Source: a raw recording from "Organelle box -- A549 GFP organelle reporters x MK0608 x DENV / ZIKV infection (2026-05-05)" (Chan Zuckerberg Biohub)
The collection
Live A549 human lung adenocarcinoma cells, each well carrying one GFP organelle marker and one mCherry virus reporter, are filmed in 3D on a spinning-disk confocal. Wells combine the antiviral MK-0608, an inhibitor of viral genome replication, or DMSO with no infection or dengue or Zika virus.

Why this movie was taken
It is one field of well D3, uninfected, with 30 µM MK-0608; the matching vehicle well is D2. Top left: GFP-G3BP1, a stress granule marker (maximum projection, which may not span the whole cell depth). Top right: label-free phase, one plane. Bottom left: mCherry pAL40, a dengue infection sensor; from general knowledge, such sensors are anchored in the endoplasmic reticulum and move into the nucleus when cut by viral protease. Bottom right: merge, GFP green, mCherry magenta. Four frames at 0, 6, 12 and 18 h after the first; time since drug addition is not given. 0.353 µm per pixel. Contrast is fixed, gamma 0.7; bright parts can saturate. Bleaching, drift and focus are uncorrected, and cells can move, divide or detach unseen between frames. Fields of one well may overlap and are not independent replicates.

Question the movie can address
Without virus but with the drug, how are G3BP1 and the sensor distributed, and do they or the cells change over 18 h?

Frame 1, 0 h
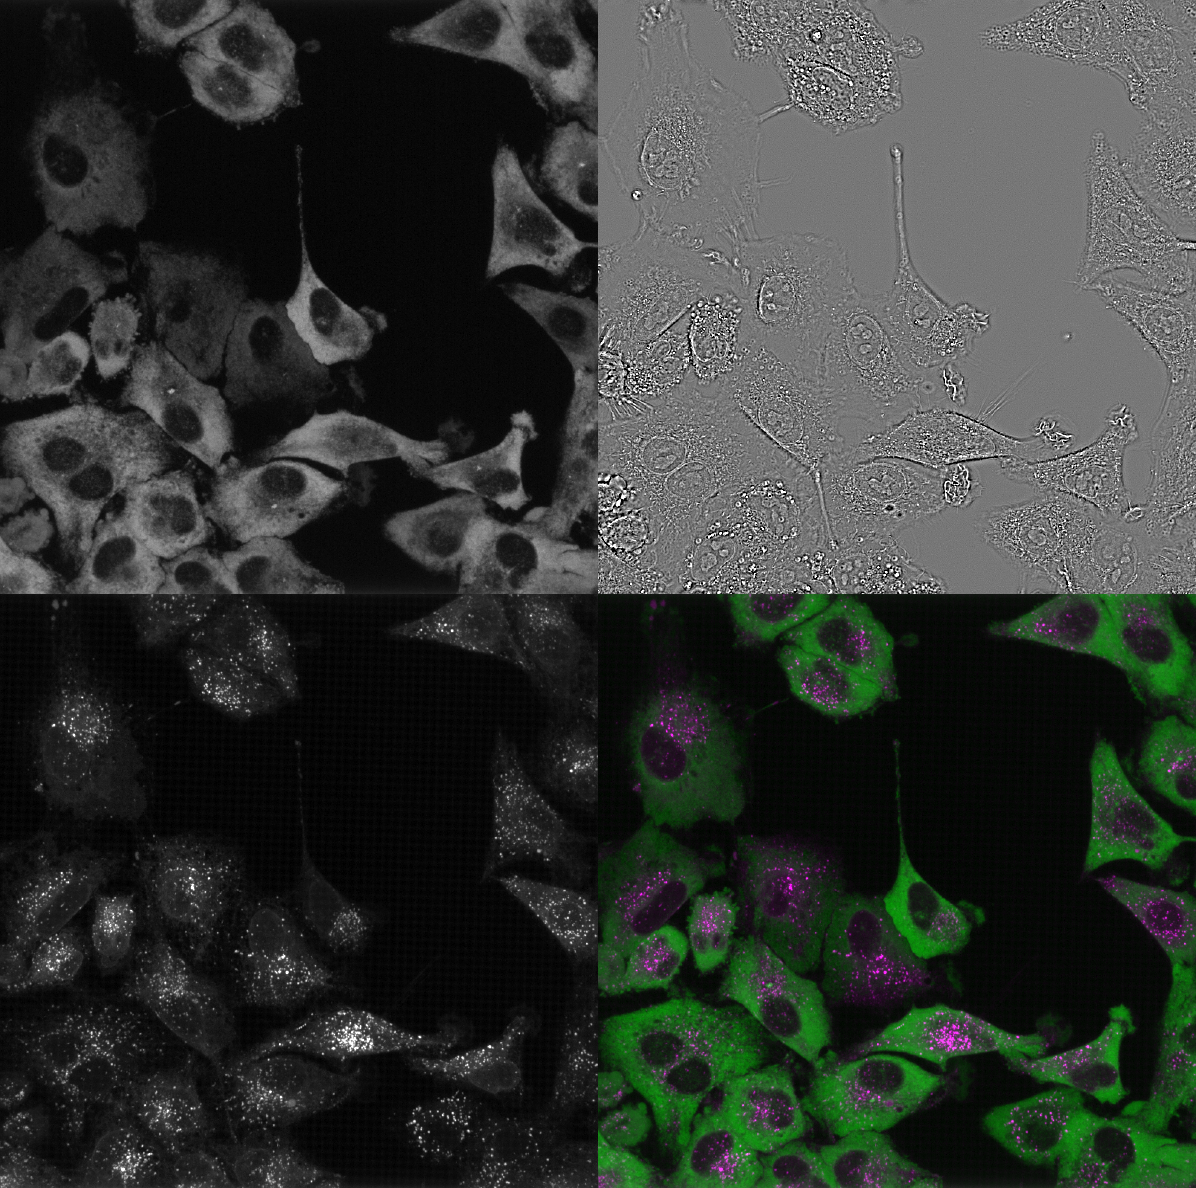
These A549 lung carcinoma cells carry two reporters of the events that dengue would provoke. G3BP1 is an RNA-binding protein that normally stays dispersed in the cytosol. When stress stalls translation, mRNA released from polysomes condenses with it into stress granules [PMC10824102]. The pAL40 sensor should be held at the ER until viral protease frees its mCherry to enter the nucleus. With no virus present, MK-0608, a nucleoside-type inhibitor of the viral polymerase, has no viral target, so this well tests whether the drug or the culture itself disturbs either reporter.

The cells look largely unstressed at this point. G3BP1 fills the cytoplasm smoothly and is depleted from interphase nuclei, with only a rare bright dot in a few cells and no field-wide granules. Its level differs between neighbours, probably reflecting unequal expression. The sensor does not concentrate in nuclei, whose weak signal is within the range of the cytoplasmic haze, and thin nuclear rims show in several cells, as expected for ER continuous with the nuclear envelope. Much of the sensor sits in puncta clustered beside the nucleus. These could be lysosomes, where mCherry resists acid quenching [PMC3931630], or sensor aggregates; no marker here distinguishes them. Vehicle fields look the same, so the puncta do not need the drug.

The layer is subconfluent, covering about 60% of the field. Cells bordering the open space are spread or polarized, and one has a long thin process opposite a ruffled end, suggesting migration. One large cell has two nuclei. At the lower-left edge, rounded refractile cells, one anchored by retraction fibres, have G3BP1 throughout and no clear nucleus, so some cells are probably already dividing.

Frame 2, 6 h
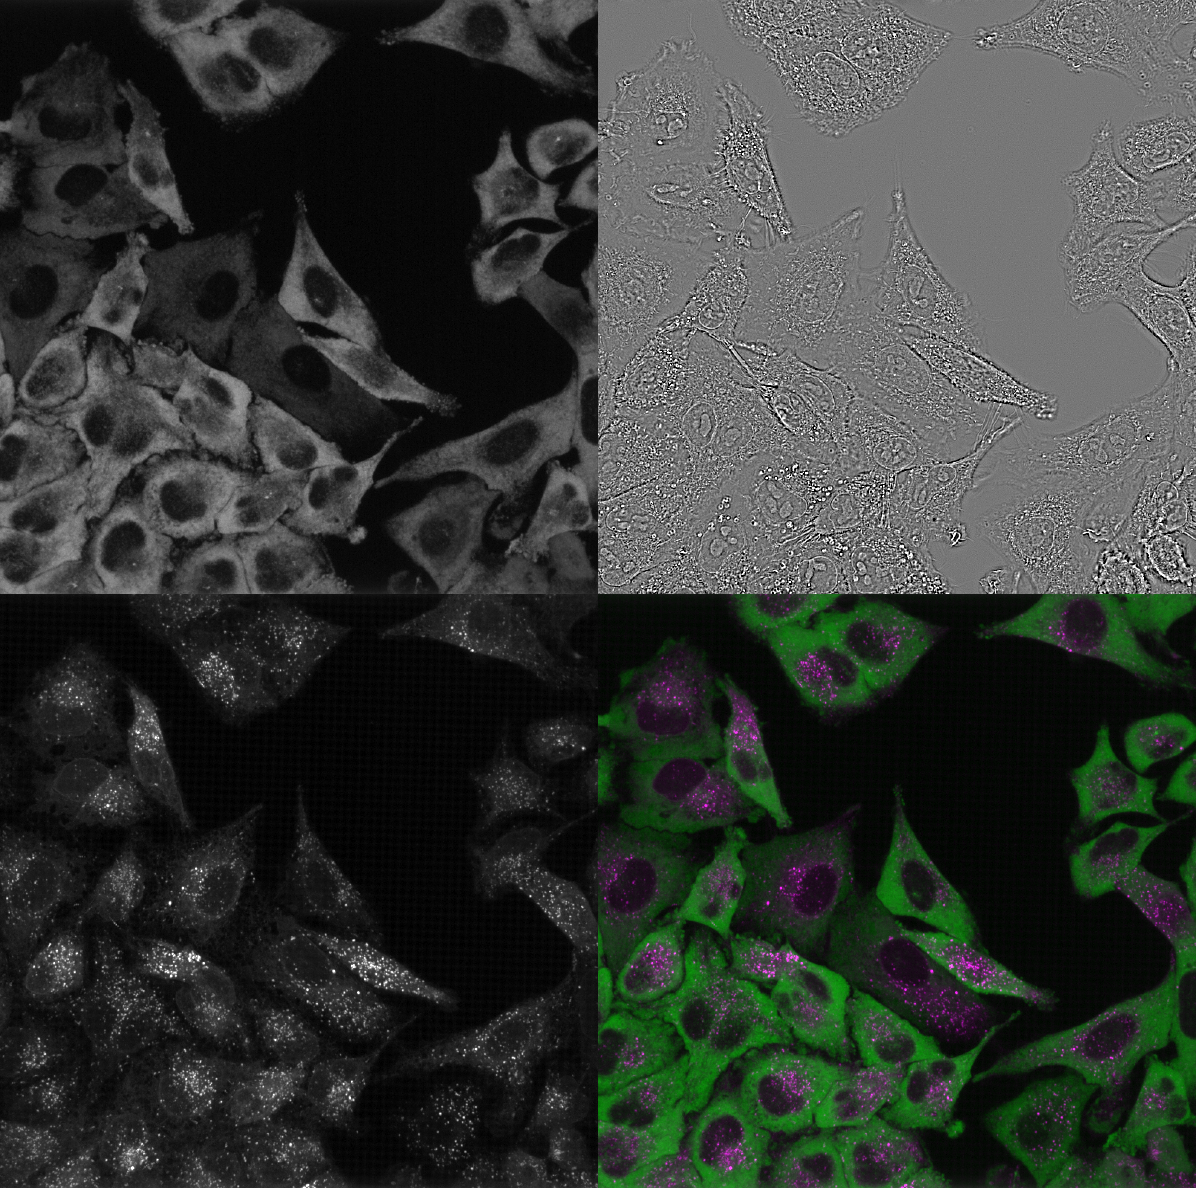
The cells spent these six hours moving, spreading and changing shape, with no sign of a field-wide stress response; they now cover about two thirds of the field. What appears to be the cell with the long thin process is now a compact triangle with a much shorter tip. Pulling in a trailing tail during migration would do this, although the intermediate steps were not filmed. Its two low-G3BP1 neighbours have spread further along the gap, while the cells behind pack more closely. Two dim cells now lie where one stood near the upper left, so it may have divided, but a cell could also have moved in. At the lower-right edge, two rounded, refractile, low-G3BP1 cells sit close together, with G3BP1 nearly throughout and no distinct dark nucleus in the clearer one. They are probably in or just leaving mitosis.

G3BP1 remains smooth and cytosolic, with only isolated bright dots, so stress granules have not accumulated despite the drug. The sensor still gathers in puncta beside the nuclei, with weak nuclear rims and no nuclear enrichment, giving no sign of cleavage. Vehicle fields also spread into their gaps over this interval, so none of this movement needs MK-0608.

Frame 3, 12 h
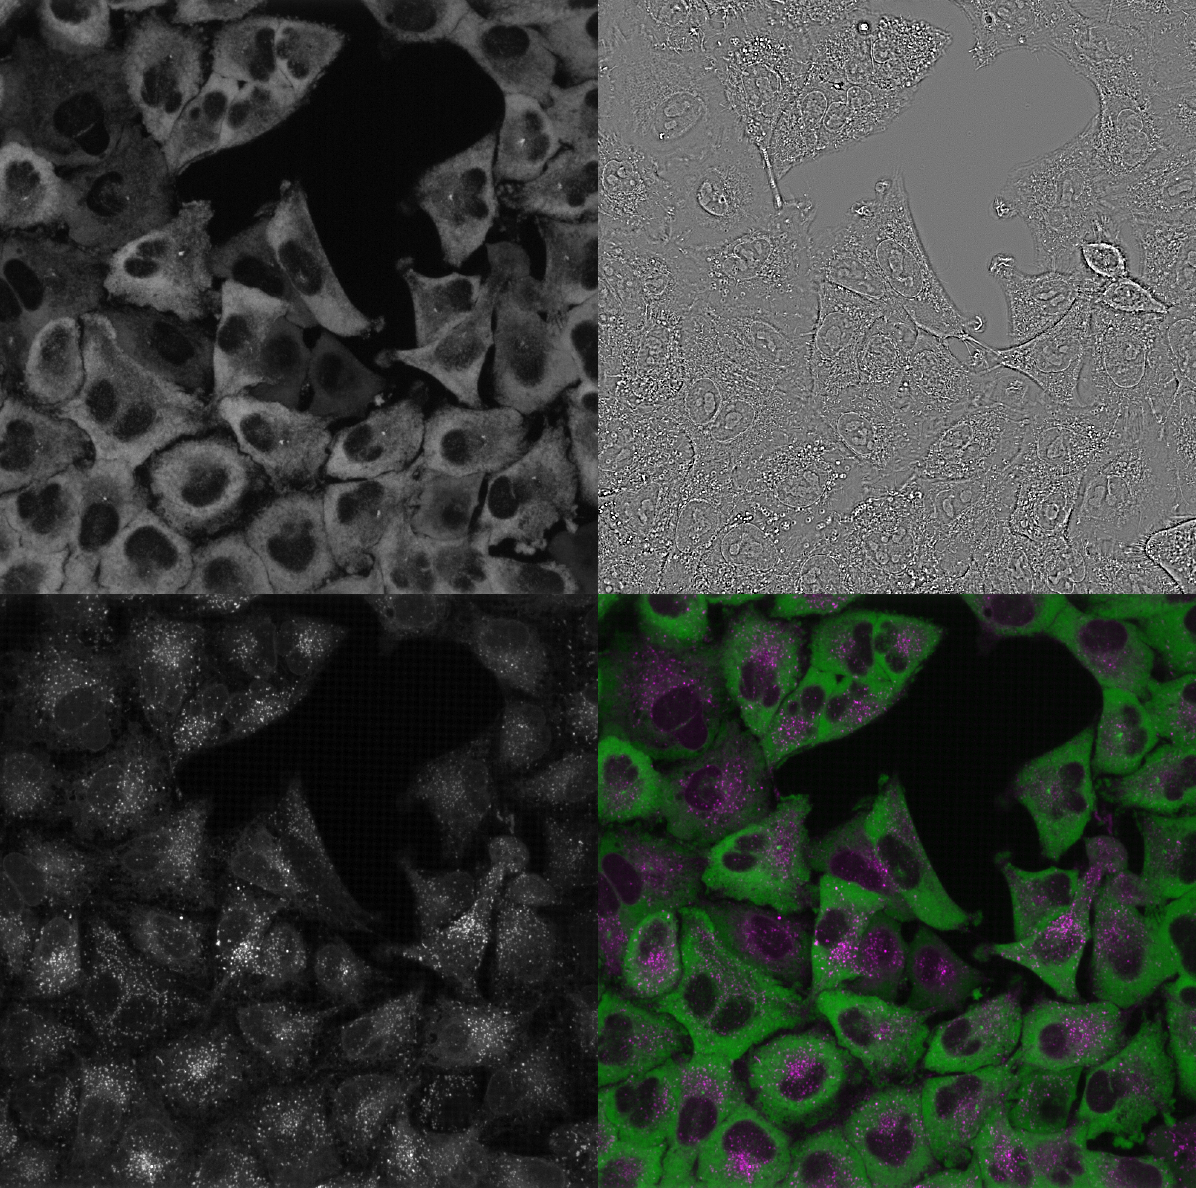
The population is probably growing as well as migrating, since cells now cover about 84% of the field and their number has clearly risen. Where two large low-G3BP1 cells bordered the gap, about four smaller dim cells now lie, and the two-cell group at the top has become a tight cluster of about four. Division of the originals would explain both, though cells could have moved in. Two small, refractile, low-G3BP1 cells lie side by side on the right flank, probably newly separated daughters. A large refractile cell with retraction fibres, cut by the lower-right edge, may be in mitosis. MK-0608 is therefore probably not blocking proliferation outright.

G3BP1 now outlines more nuclei as lobed or paired, including cells in the upper cluster where phase also shows separate nuclear outlines. Failed cytokinesis or faulty segregation could produce this. Vehicle fields show many similar nuclei, so it does not need the drug. A large binucleate cell among the packed cells, probably the one seen at the start, still has two nuclei.

G3BP1 stays smooth. A number of cells carry one or two bright dots beside an indented nucleus, more like a local pool near the centrosome than the many scattered granules of a stress response; vehicle cells have such dots too. The sensor remains in perinuclear puncta without nuclear enrichment, so cleavage is still not evident.

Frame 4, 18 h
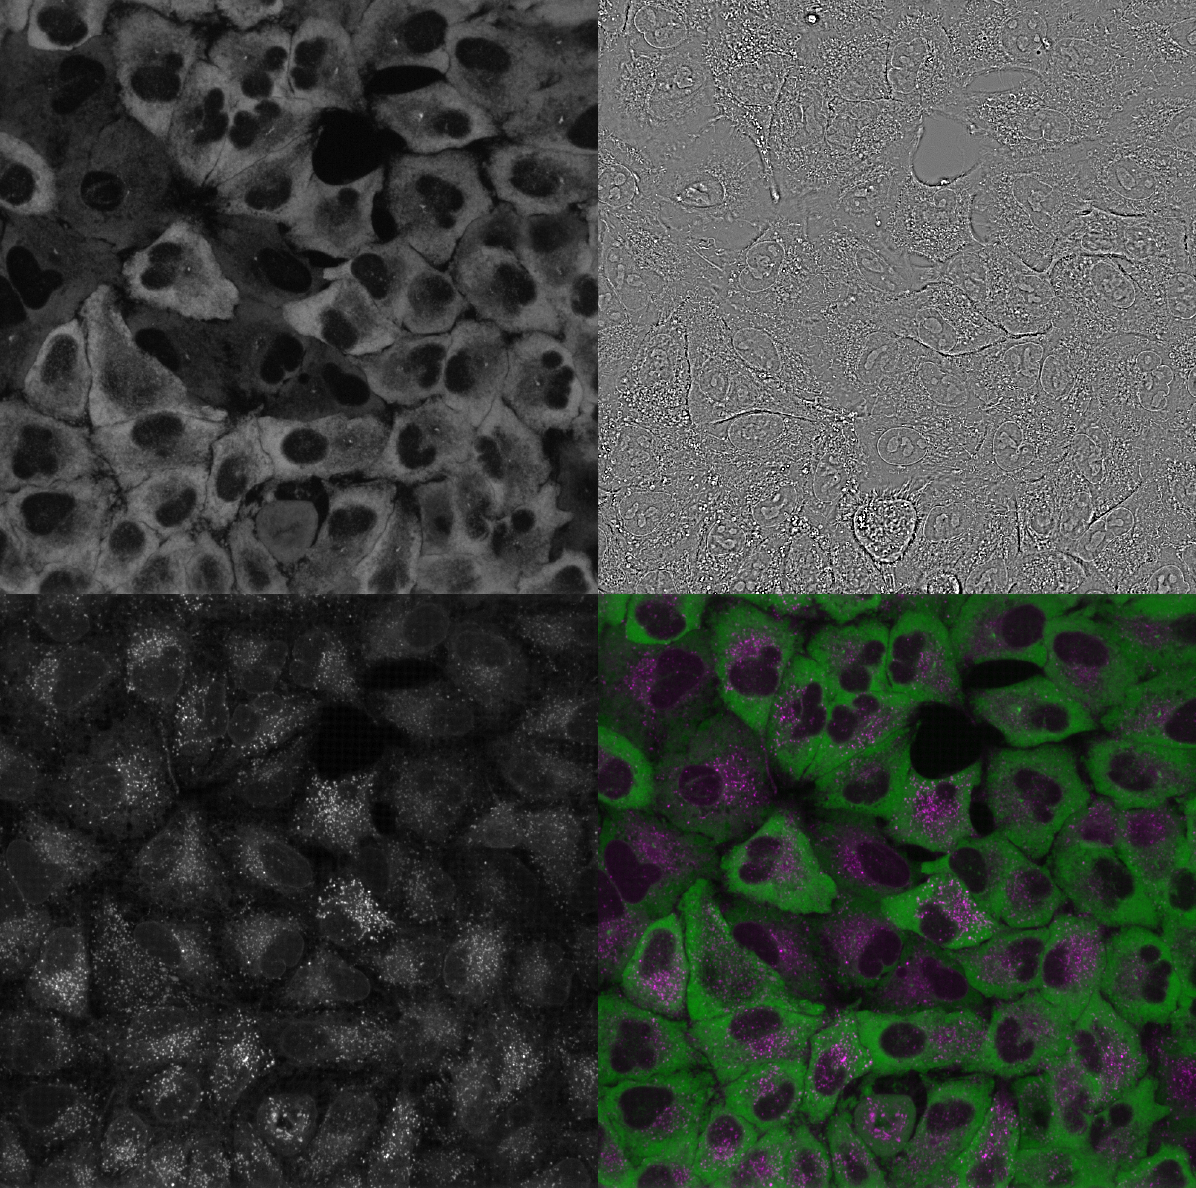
The cells have nearly closed the gap by advancing and spreading from several sides, covering about 95% of the field and leaving one rounded opening and a few slits. Proliferation probably contributes, since the cell count has roughly doubled since the first frame, although immigration cannot be excluded. The clearest dividing cell so far lies near the bottom: a rounded, refractile cell with fine retraction fibres has G3BP1 throughout its interior except for thin dark bars at the centre, and its sensor puncta ring a dark core. This fits mitosis, when nuclear envelope breakdown lets cytosolic proteins fill the cell but condensed chromosomes exclude them; its outcome is unknown. The two refractile, low-G3BP1 cells on the right flank seem to have flattened side by side, supporting the earlier reading of daughters.

Nuclei outlined as lobed or paired remain common, notably in the upper cluster. Some are real, with lobed or double outlines in phase too. Others look smooth and oval in phase where G3BP1 shows a deep notch, so cytoplasm lying over or pressing into the nucleus exaggerates lobing in the projection. Vehicle fields are just as rich in such nuclei, so MK-0608 need not be involved.

G3BP1 shows no field-wide granules at any sampled time, and the sensor stays in perinuclear puncta with weak nuclear rims and no enrichment in interphase nuclei. Its brightest puncta are about half as intense as at the start, a fading also seen without drug. Neither reporter shows a clear stress-granule or cleavage response, though brief responses between frames would be missed.

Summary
A549 cells normally keep G3BP1 dispersed in the cytosol, condensing it with untranslated mRNA into granules when stress stalls translation. The pAL40 sensor should stay at the ER unless viral protease releases its mCherry to the nucleus. MK-0608 has no viral target here. At 0 h, G3BP1 was smooth and cytosolic, and the sensor lay in perinuclear puncta, faint haze and nuclear rims, around a wide cell-free gap; a few rounded cells were probably dividing. By 6 h, cells had changed shape and spread along the gap, and one had probably retracted a long process. By 12 h, more cells occupied the field, including a probable daughter pair, and more nuclei were outlined as lobed or paired. By 18 h, cell cover had risen from about 60% to 95%, cell number had roughly doubled, and one rounded cell was clearly mitotic in appearance. Migration and spreading, probably with division, thus filled the gap while both reporters kept their basic distribution.

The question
This movie answers the descriptive question fairly clearly. All four frames show smooth cytosolic G3BP1 with only isolated dots, and sensor puncta with nuclear rims and no nuclear enrichment: interphase nuclei sit within the range of the cytoplasmic haze. Neither reporter therefore shows a field-wide stress-granule or cleavage response, although six-hour sampling would miss brief ones and the G3BP1 projection may miss some cell depth. The cells do change: they nearly close the gap, multiply and crowd together. Three vehicle fields from well D2 show the same reporter patterns, similar gap closure, dividing cells and similarly common lobed nuclei, and two more drug fields agree. No drug effect is evident, but one well per condition cannot exclude a modest one.

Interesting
1. Nuclei outlined by G3BP1 as lobed or paired become common by 12–18 h, especially in the upper cluster, but are about as common in vehicle fields, so the drug is not needed. Some are also lobed or double in phase; others are smooth ovals there, so cytoplasm over or pressing into the nucleus exaggerates the effect. Faulty segregation, failed cytokinesis or crowding could cause the real cases. I am confident that some are real, less so of the size of the increase. Test: film DNA-labelled cells in 3D every few minutes, with and without drug.

2. Some cells, with drug or vehicle, hold one or two bright G3BP1 dots beside an indented nucleus, best seen here at 12 h. They could be a centrosome-associated pool or an aggregate of overexpressed protein. Confidence is low to moderate. Test: stain pericentrin and endogenous G3BP1, and add cycloheximide, which dissolves true stress granules.

3. The brightest sensor puncta lose about half their intensity between 0 and 18 h, while nuclear rims are present throughout. Vehicle puncta also fade, by about a fifth to a half depending on the field. Bleaching, focus, dilution by division or lysosomal turnover could explain this. Confidence is high for the dimming, low for biology. Test: co-label LAMP1 and SEC61B, and compare less frequently imaged fields.

